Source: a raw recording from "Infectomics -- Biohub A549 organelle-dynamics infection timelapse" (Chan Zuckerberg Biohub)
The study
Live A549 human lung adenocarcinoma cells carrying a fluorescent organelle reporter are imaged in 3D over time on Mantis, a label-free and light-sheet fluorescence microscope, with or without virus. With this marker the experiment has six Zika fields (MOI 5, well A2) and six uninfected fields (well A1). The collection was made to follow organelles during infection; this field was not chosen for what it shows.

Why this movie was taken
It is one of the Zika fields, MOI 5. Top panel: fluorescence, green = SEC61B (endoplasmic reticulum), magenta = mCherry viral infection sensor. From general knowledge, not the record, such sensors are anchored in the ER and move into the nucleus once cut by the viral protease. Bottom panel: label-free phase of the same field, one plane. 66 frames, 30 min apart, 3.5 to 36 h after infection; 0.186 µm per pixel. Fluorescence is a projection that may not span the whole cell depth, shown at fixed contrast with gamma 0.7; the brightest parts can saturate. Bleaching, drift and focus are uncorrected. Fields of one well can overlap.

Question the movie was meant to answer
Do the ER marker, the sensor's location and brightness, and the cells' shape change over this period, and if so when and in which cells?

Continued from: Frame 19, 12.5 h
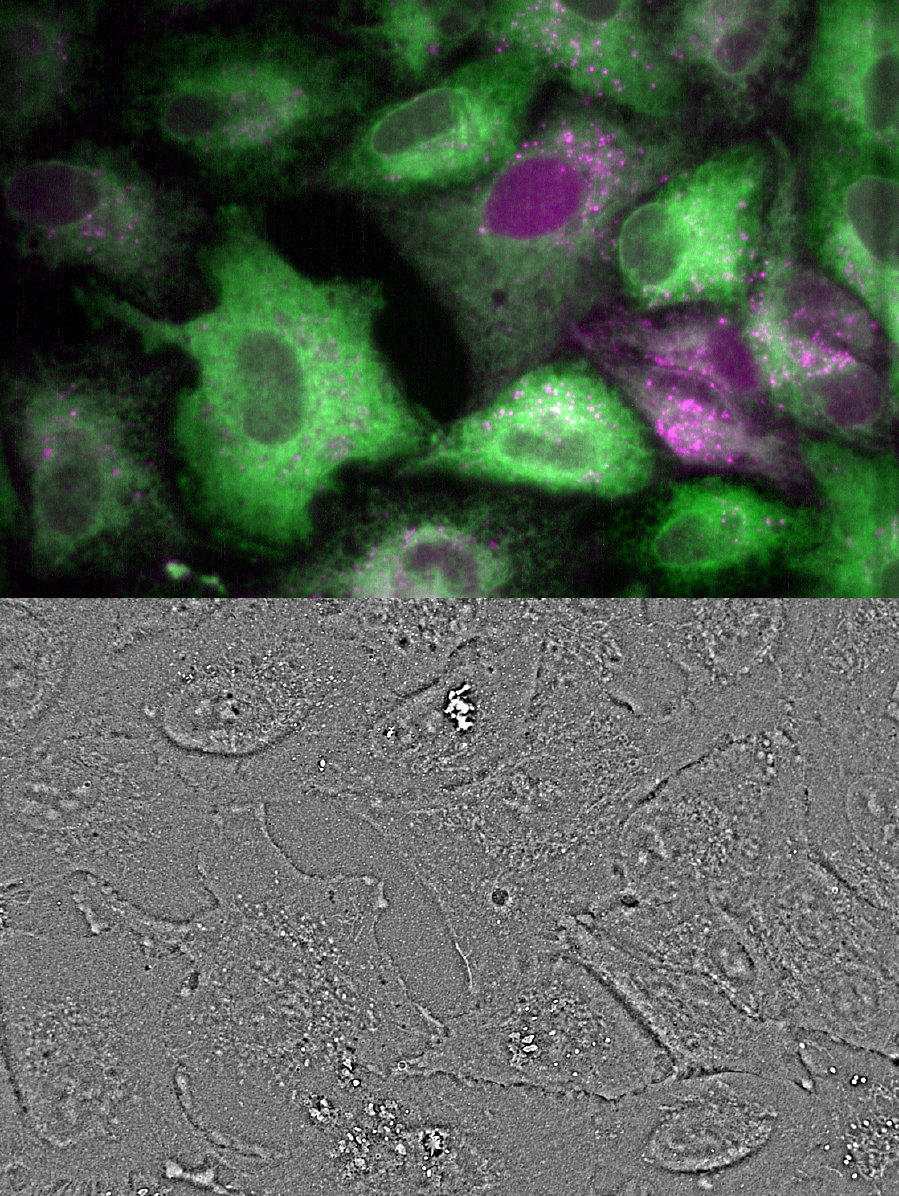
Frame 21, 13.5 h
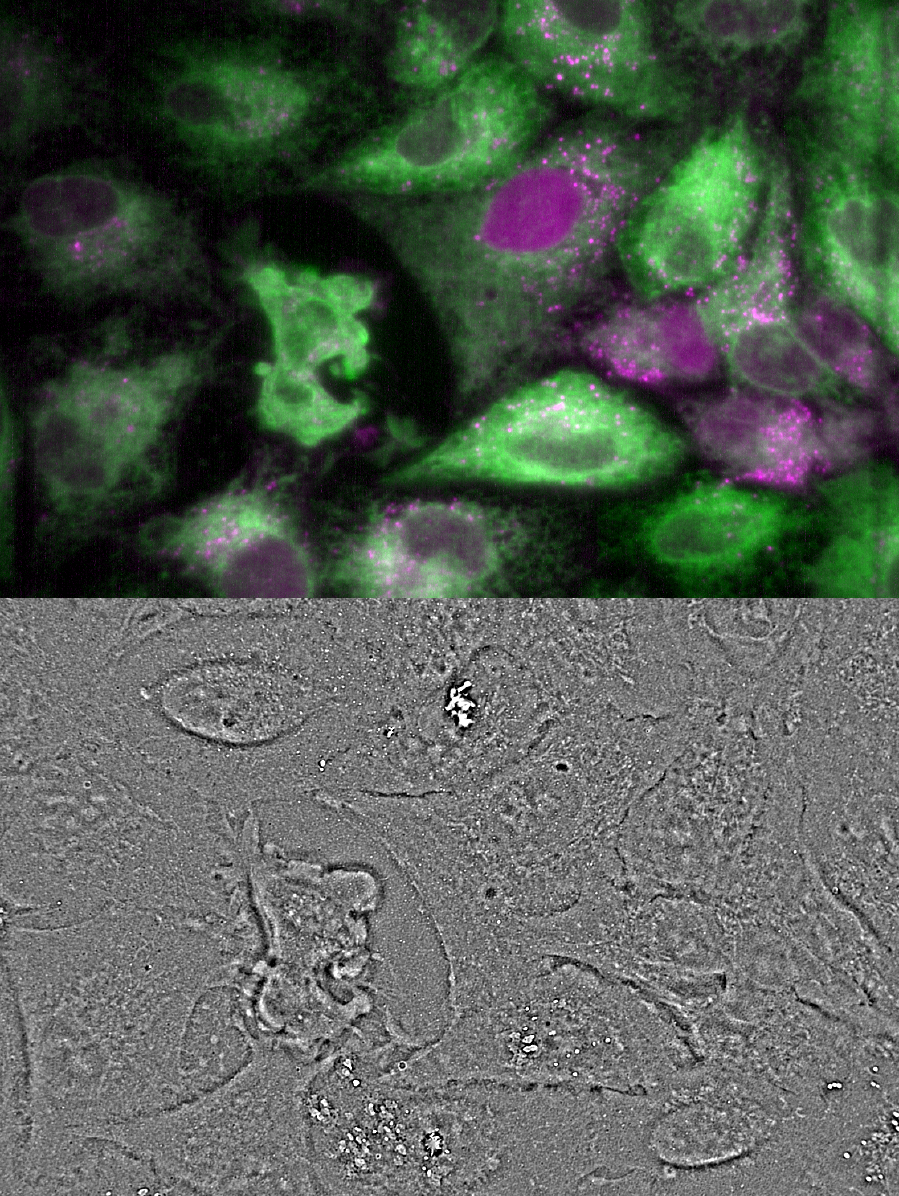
The large SEC61B-bright cell probably divides, so Zika exposure has not blocked its cell cycle either. By 13.0 h it has retracted from a broad sheet into a compact polygon tethered by retraction fibres. The smooth nuclear outline gives way to an irregular ER-poor centre, as expected when the envelope breaks down and ER is excluded from chromosomes and spindle. By 13.5 h it has two lobes, each with an ER-poor, rimmed profile that is probably a re-forming nucleus, and a deep notch between them. The surface blebs resemble the cortical blebbing common in cytokinesis. Apoptosis remains possible until the lobes spread or fragment. The retraction seen by 12.5 h may therefore have been early rounding.

The central cell keeps its nuclear mCherry high while staying flat and spread, strengthening the case for sensor cleavage. The small cell's nucleus now also outshines its diffuse cytoplasmic sensor, making cleavage there more likely, though it has compacted.

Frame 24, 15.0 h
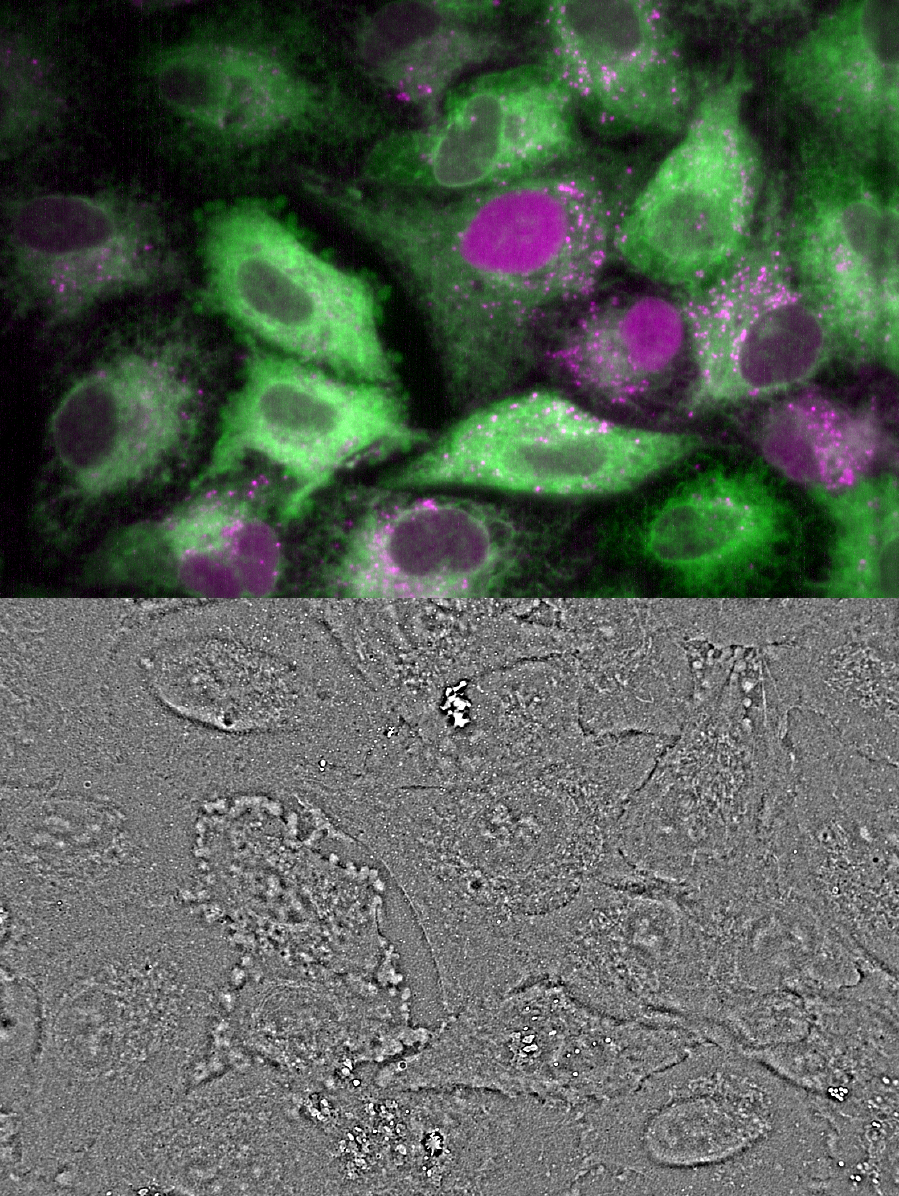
The large SEC61B-bright cell has completed division. By 14.0 h its two lobes are separate, flattening daughters with smooth, ER-rimmed nuclei, which makes the apoptosis alternative unlikely. Most respreading occurs in that first half hour. The daughters then enlarge more slowly, and the gap to the central cell narrows. Small blebs still line their free edges at 15.0 h, probably because the cortex has not fully re-attached to the membrane after mitosis; this is slow recovery, but not evidence of viral damage. Both daughters' nuclei stay low in sensor.

The small cell now gives a firmer sign of sensor cleavage. Its nucleus becomes rounder and, by 15.0 h, clearly outshines the diffuse cytoplasmic signal, while its puncta-rich neighbour's nucleus stays dim. The central cell keeps its bright nucleus and remains spread, with its ER not visibly collapsed. A vacuole at the edge of its nucleus at 14.0 and 14.5 h is gone by 15.0 h, fitting a transient macropinosome, while a smaller one on the other side of the nucleus persists throughout. Probable protease activity thus remains confined to a few cells without visible injury.

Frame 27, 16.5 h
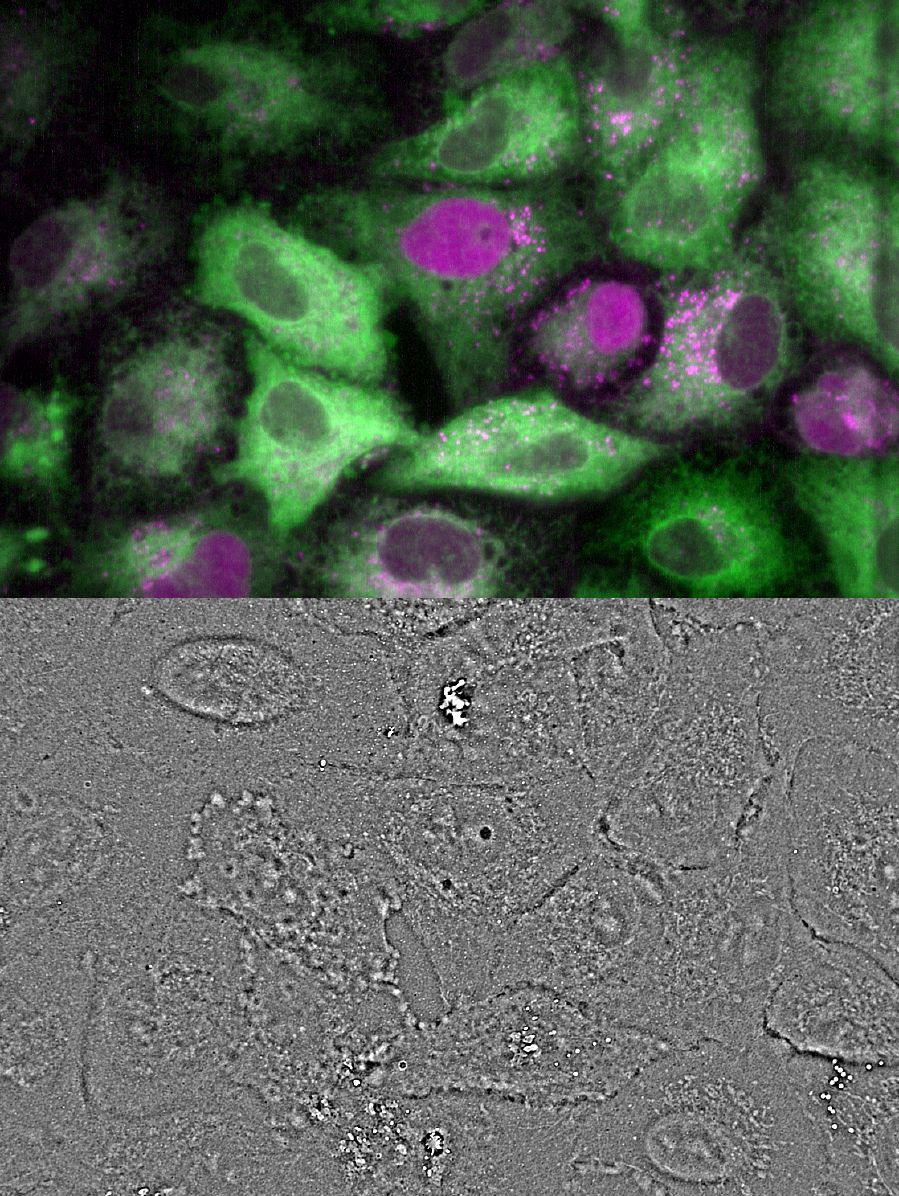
The central cell keeps both its probable sensor cleavage and its ability to move. Its nuclear mCherry stays high while the nucleus travels about 9 µm toward the recently divided pair and the puncta gather behind it. The small cell also keeps a bright nucleus as it becomes more compact, whereas its puncta-rich neighbour's nucleus remains dim. The cell below the lower daughter may be a third case, since its nuclear sensor looks stronger by 16.5 h, but it lies partly out of view.

The central cell gains another round vacuole, about 2 µm wide, by 16.0 h; it leaves a matching hole in the nuclear signal, so it probably presses into or overlies the nucleus. The older vacuole beside the nucleus is still there. Persistent macropinosomes are plausible; Zika infection can cause extensive ER-derived vacuolation in other cells (PMC6971992), but two small vacuoles prove nothing.

The daughters lose many blebs, fitting cortical recovery, and the ER-bright cell to the central cell's other side retracts its tail and broadens.

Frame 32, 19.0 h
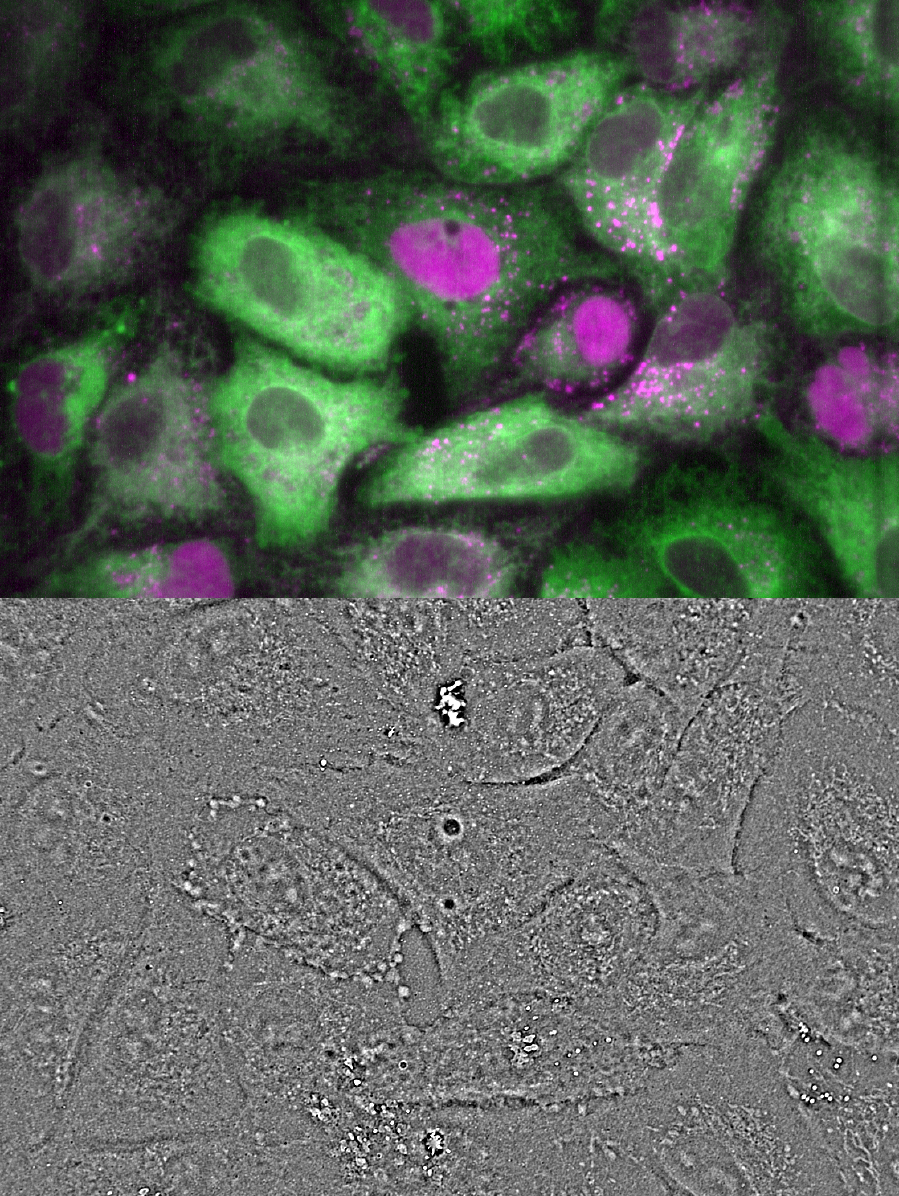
Probable sensor cleavage now extends to the puncta-rich daughter of the cell that divided in the gap, which has slid to the far side of the puncta-rich neighbour. Its nuclear mCherry rises steadily from about 15.5 h, becomes a clear, lobed nucleus by 17.5 h and stays bright as the cell loses its thick phase border, so it is spreading rather than rounding. This cell therefore divided several hours before its sensor moved. The central and small cells keep bright nuclei, while the two daughters of the large ER-bright cell keep dim ones. This uneven timing would fit differences in viral entry, replication or sensor level.

The puncta-rich neighbour reorients: its puncta gather tightly by 17.0 to 17.5 h, then sweep around the small cell as its nucleus moves about 8 µm the other way. Microtubule motors carrying lysosomes around a shifting centrosome could explain this.

The central cell's nuclear-overlying vacuole shifts to the nuclear edge and grows to about 3 µm; the second persists. Its puncta scatter around the nucleus, but its ER shows no clear collapse. The upper daughter still has marginal blebs, so its cortical recovery remains incomplete.

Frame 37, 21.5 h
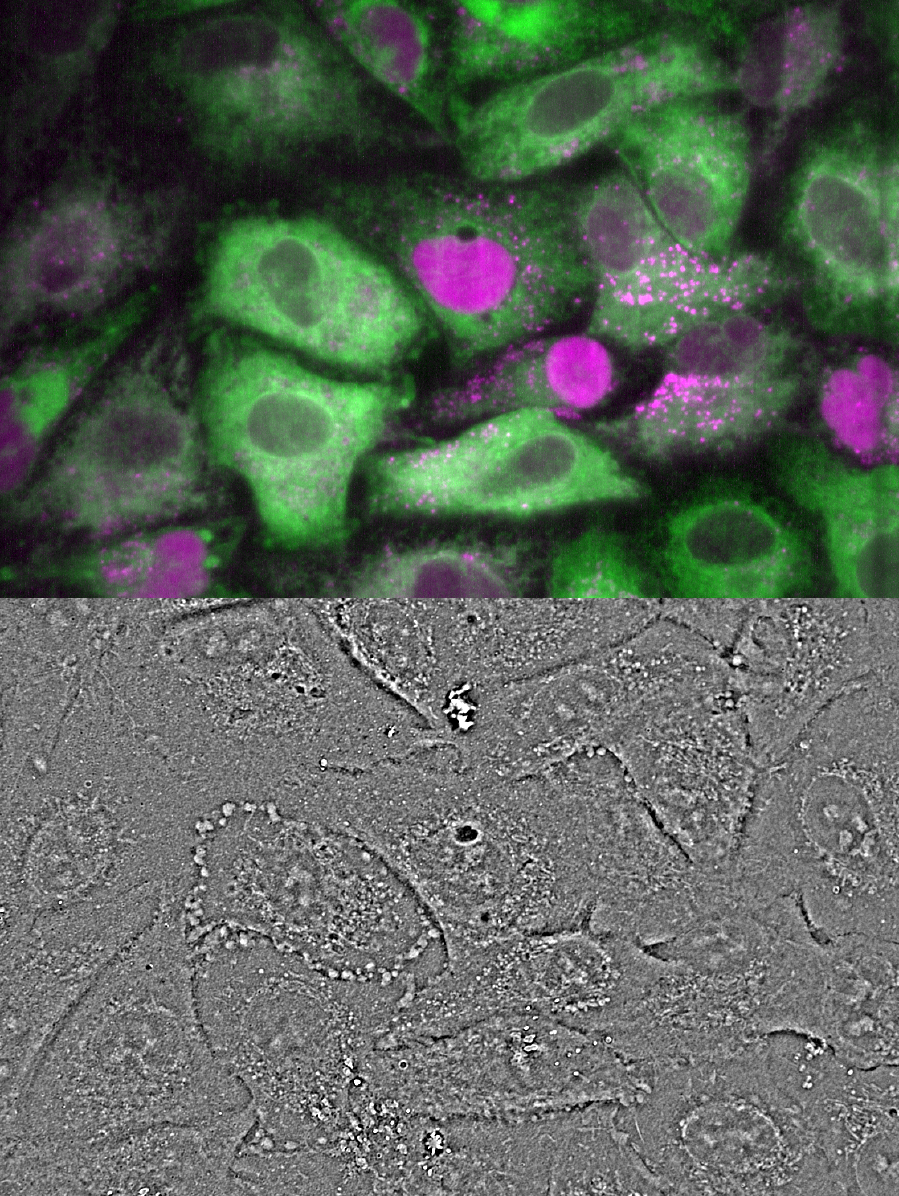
The ER itself now shows its first marked reorganisation. At the field edge above the central cell, a cell only partly in view carries a dense, one-sided ER mass by 20.0 h, far denser than its thin surrounding network; it is already dense when it comes into view, so its assembly is not seen. Beside it, a cell with moderate nuclear sensor crowds its ER against one side of an increasingly indented nucleus by 21.0 h. In other cells Zika gathers host ER into perinuclear main replication compartments that multiply from about 16 h (PMC10754076), so these are plausible examples.

Probable sensor cleavage persists in the same cells without stopping their movement. The small cell keeps a bright nucleus as it stretches toward the recently divided pair, its puncta strung along the new extension. The central cell stays spread; its vacuole, about 4 µm long by 21.5 h, indents the nucleus, but its ER shows no collapse. The puncta-rich neighbour's nucleus becomes lobed yet stays dim.

The ER-dim, puncta-rich cell above slides past its ER-bright partner, its nucleus travelling roughly 14 µm as its puncta swing ahead of it. Both nuclei show only weak sensor.

The upper daughter's margin is now almost continuously beaded, while its sister's is mostly smooth. Slow post-mitotic recovery no longer explains this eight hours after division; its low nuclear sensor gives no link to protease activity.

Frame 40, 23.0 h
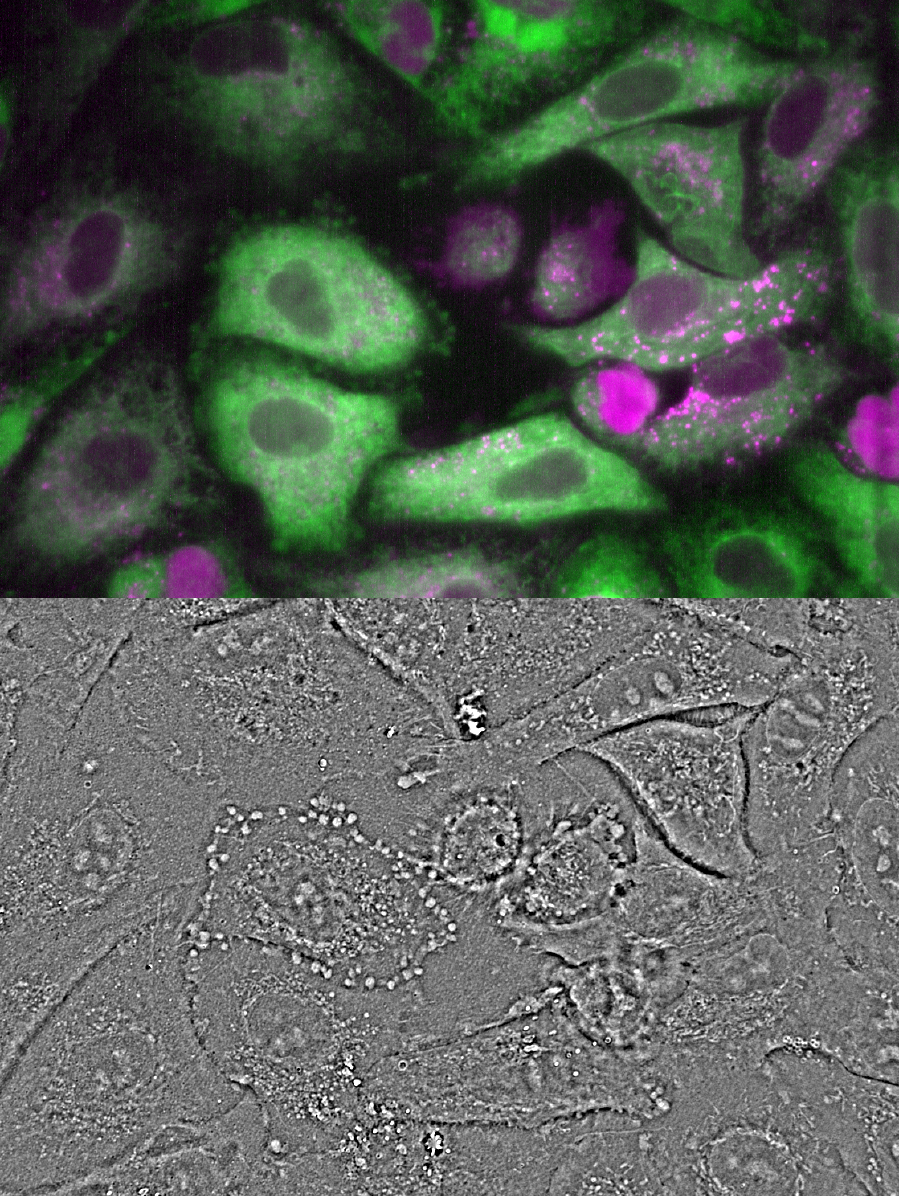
The central cell enters mitosis and probably divides despite its probable sensor cleavage, so the presumed protease activity has not blocked its cell cycle. By 22.0 h its nuclear mCherry spreads through the whole cell while the cell is still broad, as expected when the nuclear envelope breaks down and releases soluble mCherry; the fall in nuclear signal is therefore not lost cleavage. It then rounds up on retraction fibres by 22.5 h and becomes two rounded bodies by 23.0 h. Blebs on the larger body contain diffuse sensor but little ER, fitting cytokinetic blebbing, though death remains possible until the bodies spread and their nuclei refill.

The ER-bright partner above probably follows: by 23.0 h its clear nucleus is replaced by curled ER strands, its sensor redistributes and its edges contract.

The small cell withdraws its extension abruptly after 22.5 h and becomes compact and blebbed. Its mCherry remains in an indented nucleus, so its envelope still retains the sensor; neighbour-related tension loss, pre-mitotic rounding or early injury could explain this.

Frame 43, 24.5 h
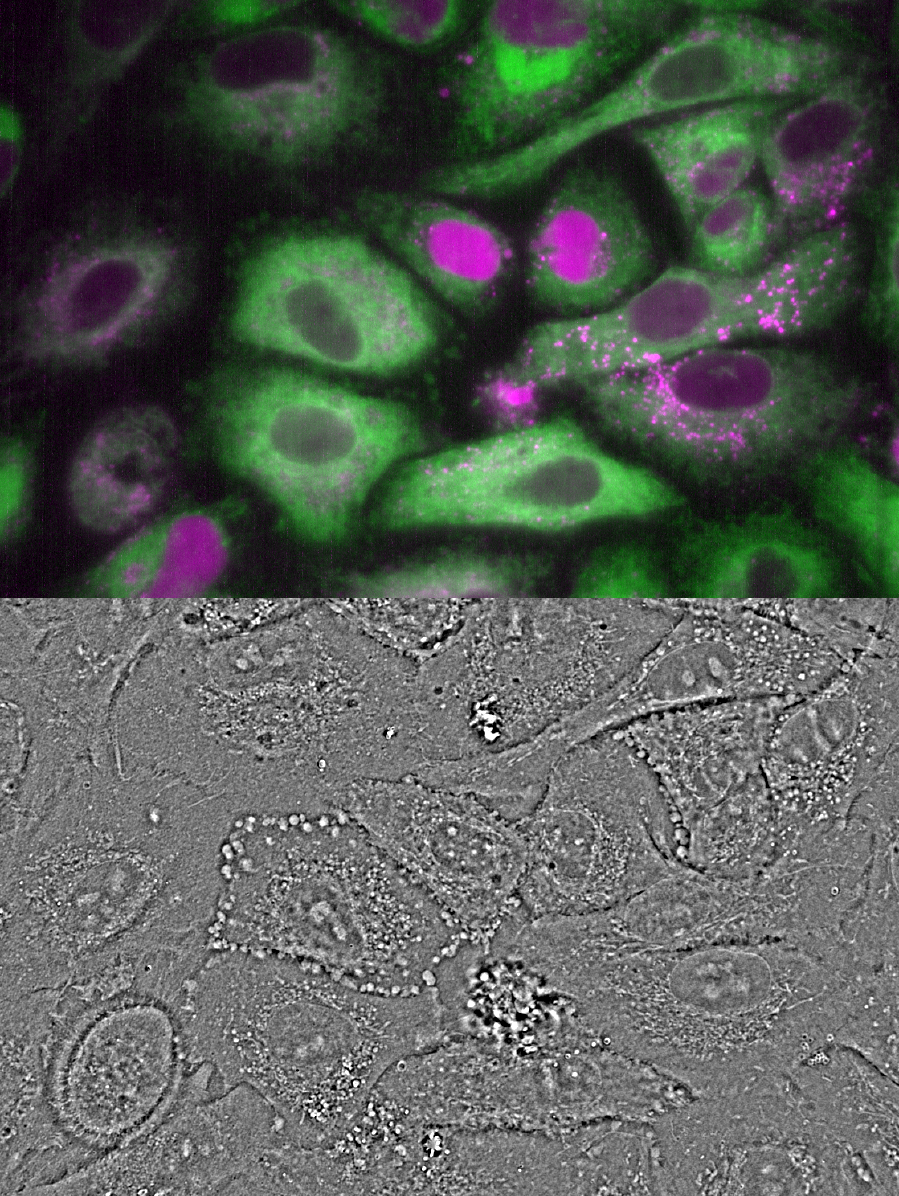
The small cell dies, the first clear loss among those with probable sensor cleavage. Between 23.0 and 23.5 h its compact body becomes a shrunken, coarsely blebbed mass in phase; its nuclear mCherry and most ER signal go, leaving a sensor-bright fragment by 24.5 h. Its earlier compaction now looks like the start of death, probably apoptosis, though envelope or membrane rupture is also possible. Zika could be the cause, but one death cannot show it.

The central cell has divided successfully. Both daughters have flattened and refilled their nuclei with mCherry by 23.5 h, as expected when nuclear import resumes on soluble sensor. The same nuclear signal therefore accompanies survival here and death next door.

The ER-bright partner also divides: round at 23.5 h, two bodies at 24.0 h, ER-rimmed nuclei at 24.5 h. Those nuclei hold some sensor, a possible hint of cleavage that must persist. Beyond the recently divided pair, another cell rounds by 24.5 h around an ER-poor centre, probably entering mitosis.

